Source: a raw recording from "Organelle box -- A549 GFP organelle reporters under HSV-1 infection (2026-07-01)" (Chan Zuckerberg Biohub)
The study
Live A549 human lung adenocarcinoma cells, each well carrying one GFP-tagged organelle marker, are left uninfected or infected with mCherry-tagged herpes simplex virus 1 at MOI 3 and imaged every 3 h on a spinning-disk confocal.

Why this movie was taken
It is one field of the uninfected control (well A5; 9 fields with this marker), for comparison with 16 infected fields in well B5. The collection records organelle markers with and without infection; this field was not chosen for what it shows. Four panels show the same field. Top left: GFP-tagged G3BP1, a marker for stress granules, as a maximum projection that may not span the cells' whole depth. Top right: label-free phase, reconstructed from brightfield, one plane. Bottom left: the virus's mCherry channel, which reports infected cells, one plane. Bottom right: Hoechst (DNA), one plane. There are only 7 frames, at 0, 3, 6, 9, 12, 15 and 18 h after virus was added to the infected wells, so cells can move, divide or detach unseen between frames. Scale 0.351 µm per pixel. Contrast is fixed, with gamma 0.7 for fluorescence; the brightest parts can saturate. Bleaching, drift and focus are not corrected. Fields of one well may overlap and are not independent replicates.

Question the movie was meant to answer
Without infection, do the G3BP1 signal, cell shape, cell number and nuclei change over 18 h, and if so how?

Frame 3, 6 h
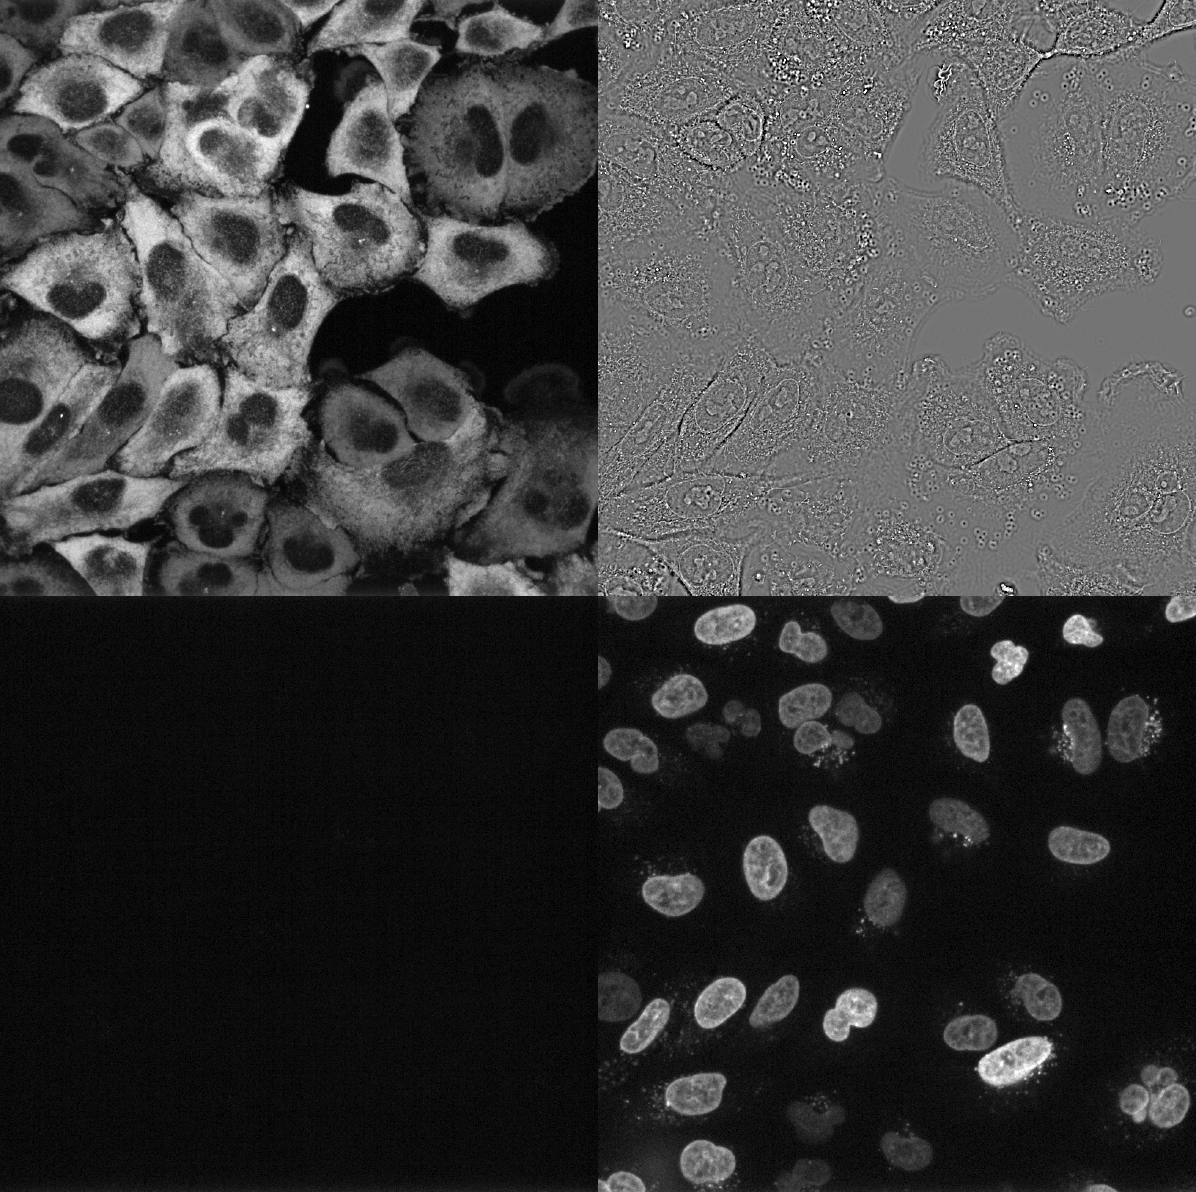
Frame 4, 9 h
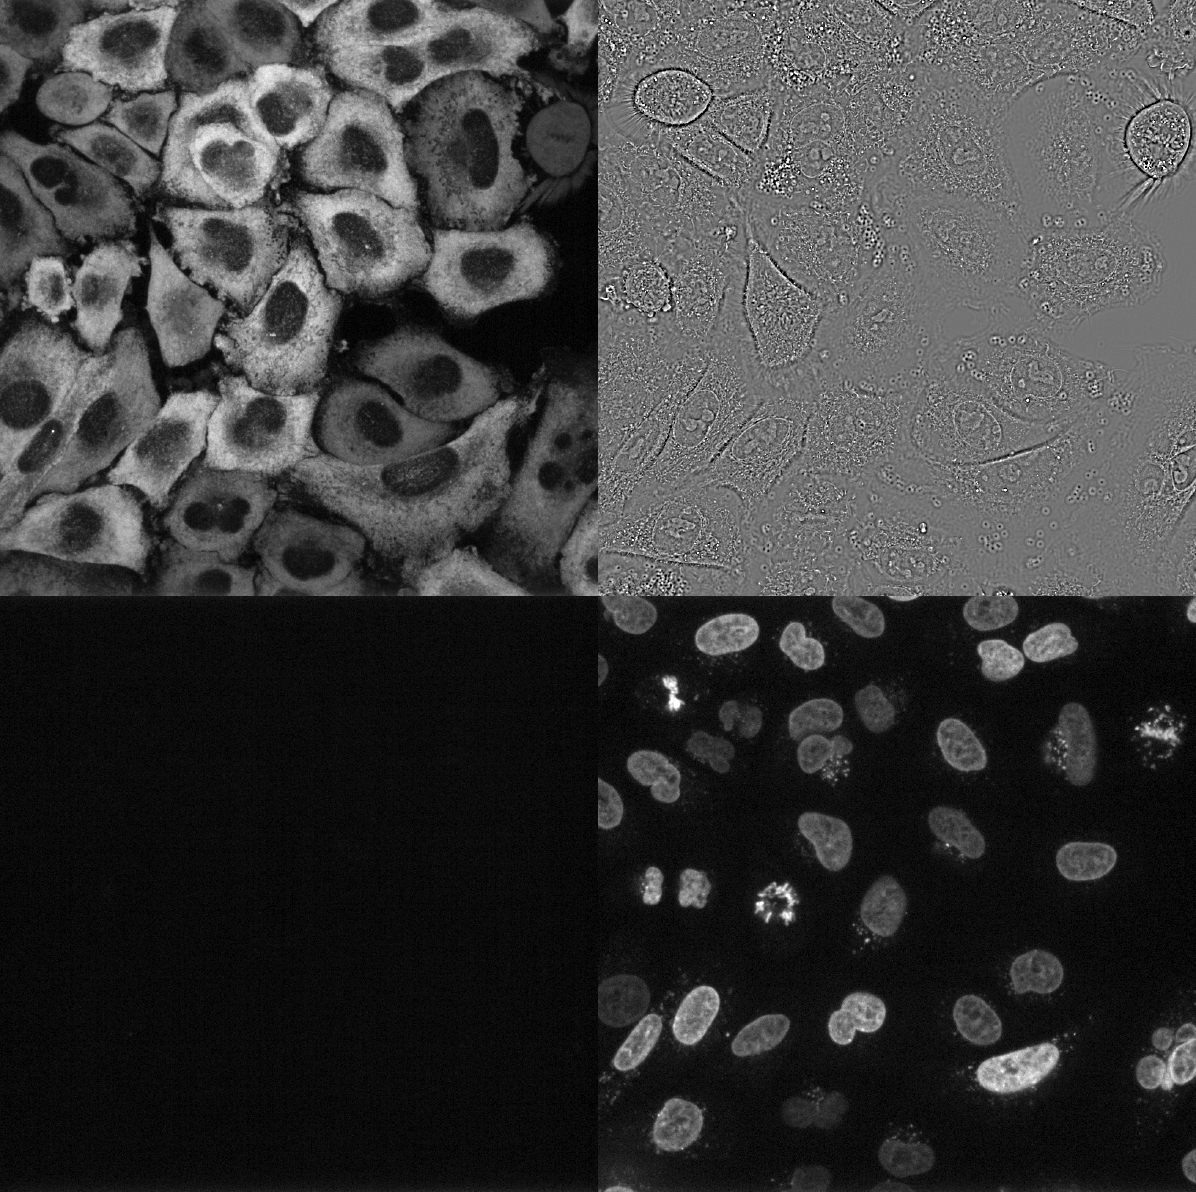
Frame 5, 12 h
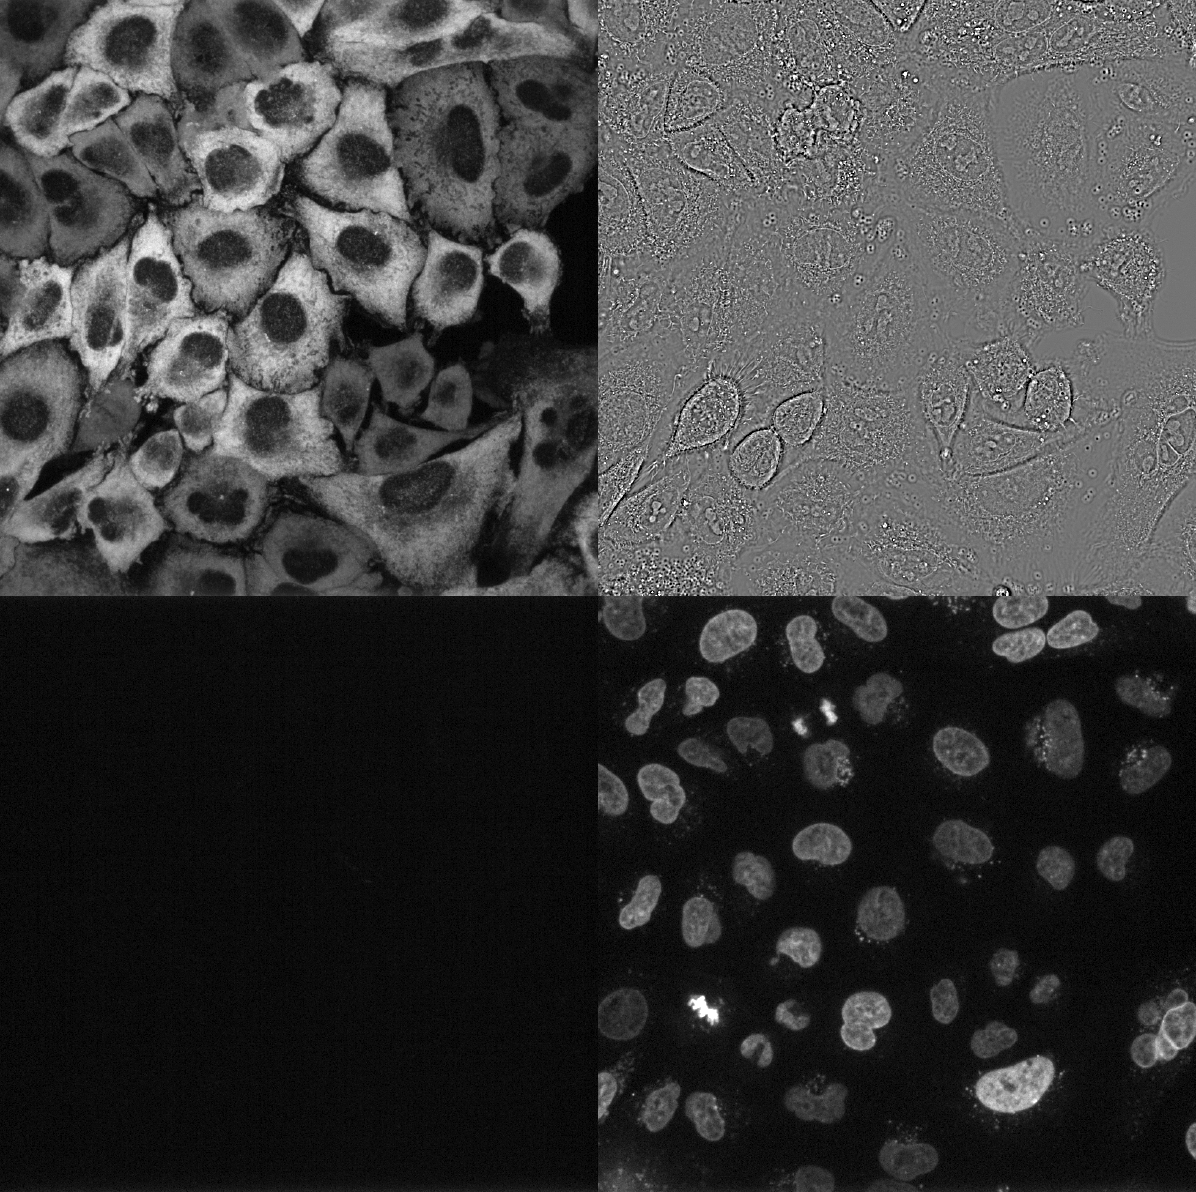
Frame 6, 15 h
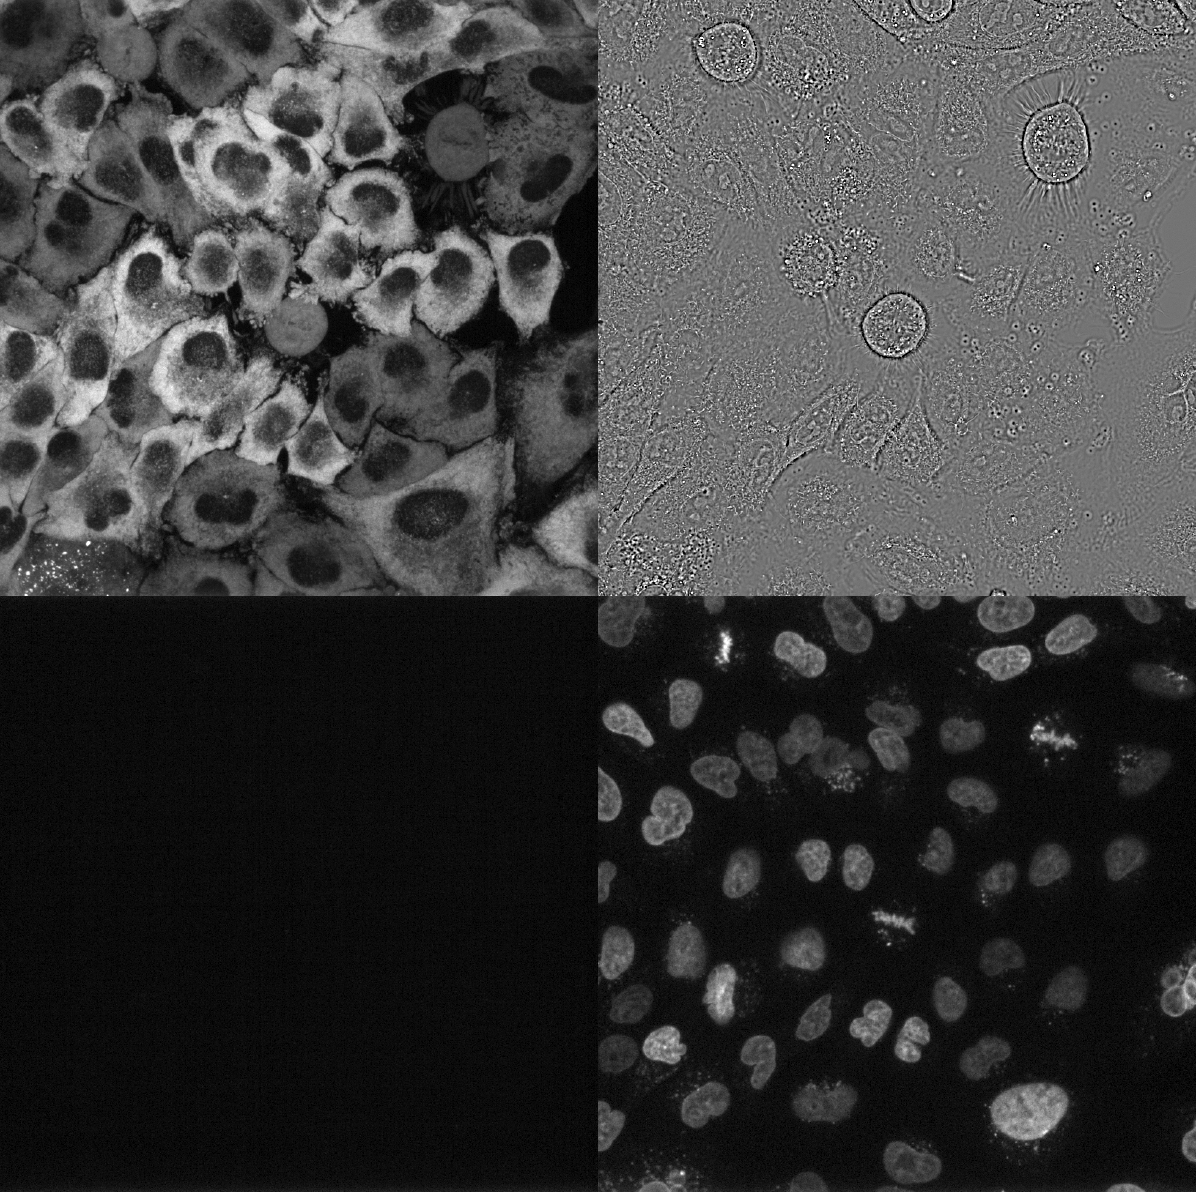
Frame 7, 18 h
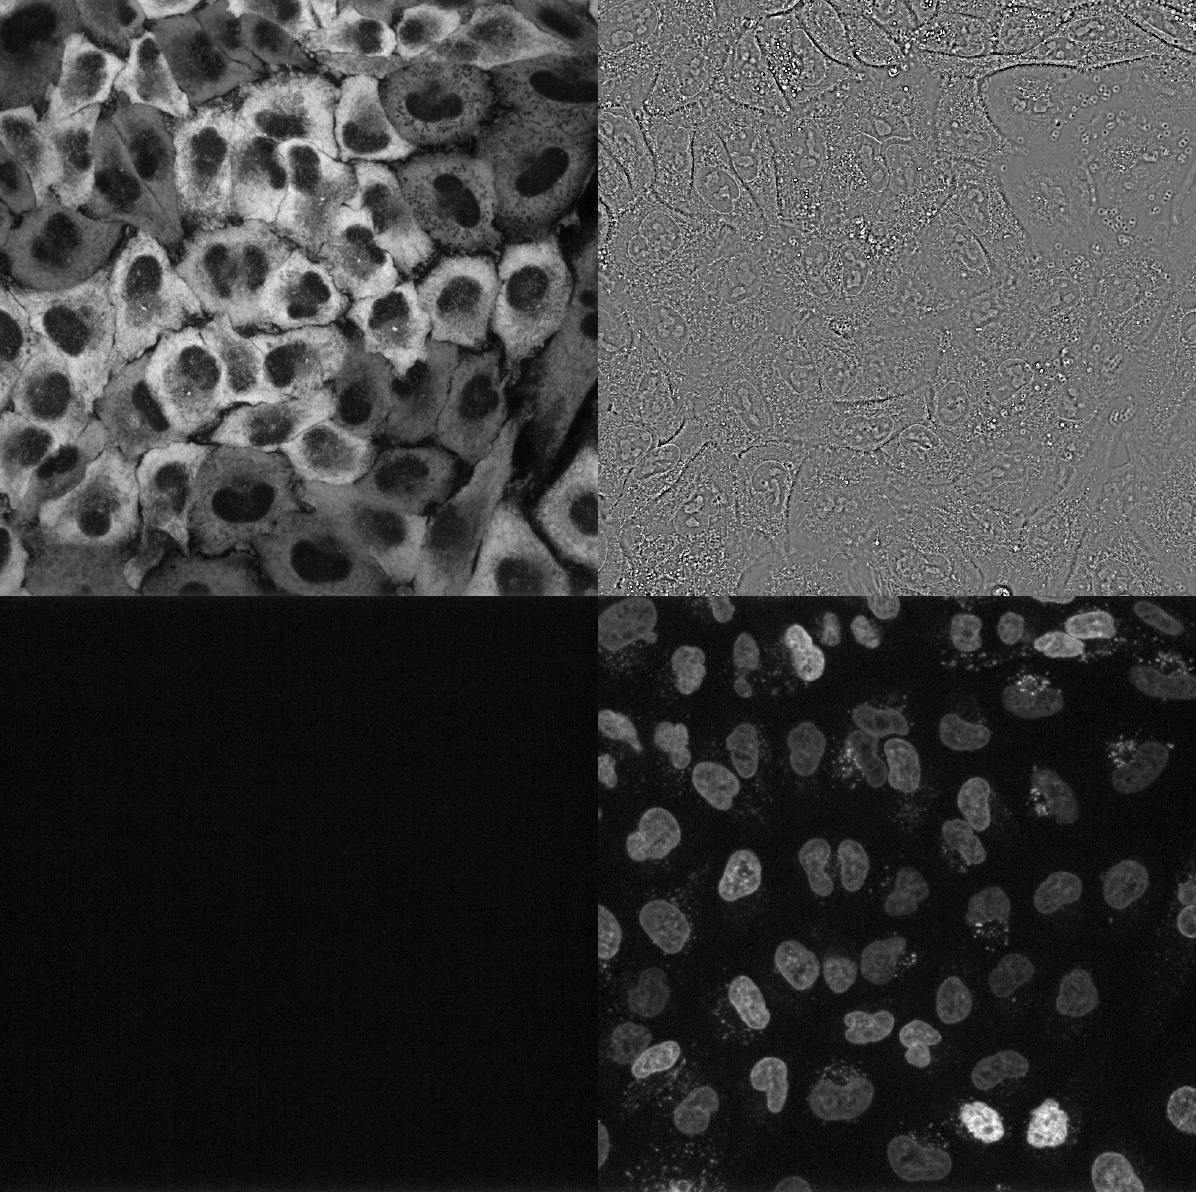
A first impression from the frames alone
One unstressed-control cell fills with G3BP1 puncta at 15 h and has none visible at 18 h. About 60 bright puncta occupy cytoplasm that was smooth at 12 h, while adjoining cells stay diffuse. Known stress-granule behaviour allows assembly and clearance well within 3 h, so a private, reversible translation stall is a reasonable inference. The cell was already coarsely granular in phase at 9 and 12 h, so damage or vacuolation may come first. It is also among the dimmer G3BP1 cells, while much brighter neighbours form no granules, so high tagged-G3BP1 level alone does not explain it. The puncta do not coincide with Hoechst specks in the one plane shown. Aggregates, autofluorescence and a change in focus or position remain possible. It matters for the infected wells because uninfected cells may sometimes score positive.

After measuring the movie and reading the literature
Stress-granule-like spots in one uninfected cell
In one of four uninfected fields, one cell showed dozens of bright spots of the stress-granule protein G3BP1 in a single frame at 15 h and none visible at 12 or 18 h; this resembles the rare spontaneous stress granules already reported in unstressed cells, but what the spots are and whether it is the same cell throughout are untested.

G3BP1 is a scaffold of stress granules, droplets of stalled mRNA and protein. It is normally smooth in the cytoplasm. The question here is whether one uninfected cell briefly formed such granules. The tests that would settle it, a second granule marker, an untagged line, raw stacks and imaging every few minutes, cannot be run on this file.

What is seen is clear. A large, dim cell on the lower-left edge holds dozens of compact spots at 15 h, and the same place is smooth at 12 and 18 h. I measured 59 objects, median 1.1 µm across. This is 1 cell in 1 of 28 uninfected frames, from four fields of one well. The densest strict-detector cluster was 32 spots, against at most 13 in the other 27 frames; that 13 was mottled cytoplasm. A looser setting did not separate them, and the strict one missed some visible puncta in infected fields, so sparser control cells could be overlooked. Punctate cells were visible in both infected fields opened.

Whether G3BP1 moved into the spots is unresolved. Light between spots seemed about 20% lower at 15 h, but the mask left few pixels and favoured dark ones, and the control windows failed. Two measurements go the other way: the unmasked median did not fall, and mean signal with spots rose about 37%.

A maximum projection cannot create compact spots from smooth planes, but it overweights bright ones, may raise the mean, and could hide spots outside its depth at 18 h. Whole-field sharpness was steady, which does not exclude a local change. The seven frames are not averaged, but 3 h gaps leave cell identity inferred. Spots do not coincide with Hoechst specks beyond chance, and tend slightly away from phase granules. The coarse phase texture was present from 9 through 18 h, so it does not track the spots.

I judge a spontaneous stress-granule episode about 65% likely. Cause, translation stall and true clearance are untested, and I claim nothing beyond this cell.

No paper comes with the record. The nearest paper I opened, PMC12439591, reports spontaneous G3BP1/PABP1 granules in under 1% of unstressed U-2 OS cells. In A549 G3BP1-GFP cells, drug-induced granules peak at 40 min and mostly clear within 3 h of washout (PMC12978184), so the timing is plausible. What remains new is at most one live case with before, during and after frames. It is a modest caution that a punctate cell in an infected well is not, alone, proof of infection.

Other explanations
1. Other G3BP1 assemblies (paracrine-type granules, clearing aggregates): about 12%. For: single marker; paracrine granules are small, numerous and gone within 20 min of stress removal (PMC8976915). Against: those needed supernatant from infected cells.
2. Cell substitution or an overlying fragment at 15 h: about 10%. For: 3 h gaps, edge cell, changing outline, higher mean GFP. Against: position and coarse phase texture at 9-18 h.
3. Autofluorescent vesicles or lipofuscin: about 7%. For: vesicle-rich cell; mean GFP rises. Against: phase granules persist at 12 and 18 h without GFP spots; no Hoechst coincidence. Spots do not sit on phase granules: r = -0.05, 4th percentile of shifts, and the earlier, 2-px misaligned test also found low phase contrast at spots (25.3, shift mean 33.7, SD 3.3). Phase is one plane, so this is not decisive.
4. Local depth or projection change: about 6%. Against: whole-field sharpness steady; cannot be excluded locally.
5. High tag level: not supported; brighter neighbours lack such puncta.

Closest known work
Nearest: PMC12439591 (opened at passages). Spontaneous stress granules, with GFP-G3BP1 and PABP1 together, in <1% of rescued U-2 OS cells without stress, associated with low phospho-Rb; a legend gives 34/4988, 24/4558 and 27/4667 cells with granules (apparently the wild-type U-2 OS panel). Same: rare unstressed cells with G3BP1 puncta. Differs: U-2 OS; second marker; immunostained images; no in-cell appearance and clearance in the passages I read. Left as new: at most one A549 cell with before, during and after frames.
PMC12978184 (opened): A549 G3BP1-GFP knock-in; drug-induced granules peak at 40 min; positive cells 74% after washing, 12.6% at 3 h. Same cell type and a like reporter; differs: applied stressor.
PMC6399301 (opened at passages): spontaneous small granules in mouse liver varying with circadian time.
PMC8976915 (opened at passages): paracrine G3BP1 granules in cells given supernatant from infected cells.
PMC9434235 (search result only): imaging-associated condensation in worm germ line.

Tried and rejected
Loose detectors (0.25 cut) flagged edges and mottled cytoplasm and did not separate the target. One script printed nothing and was rewritten. The first overlap test used panel origins about 2 px off; a check replaced it. Control windows for between-spot intensity failed, so the between-spot dip is demoted from supporting evidence to a weak hint. Conservation of signal was tried and not found. Cells were not counted, so no per-cell rate is given. The remaining decisive tests need raw stacks or new staining.

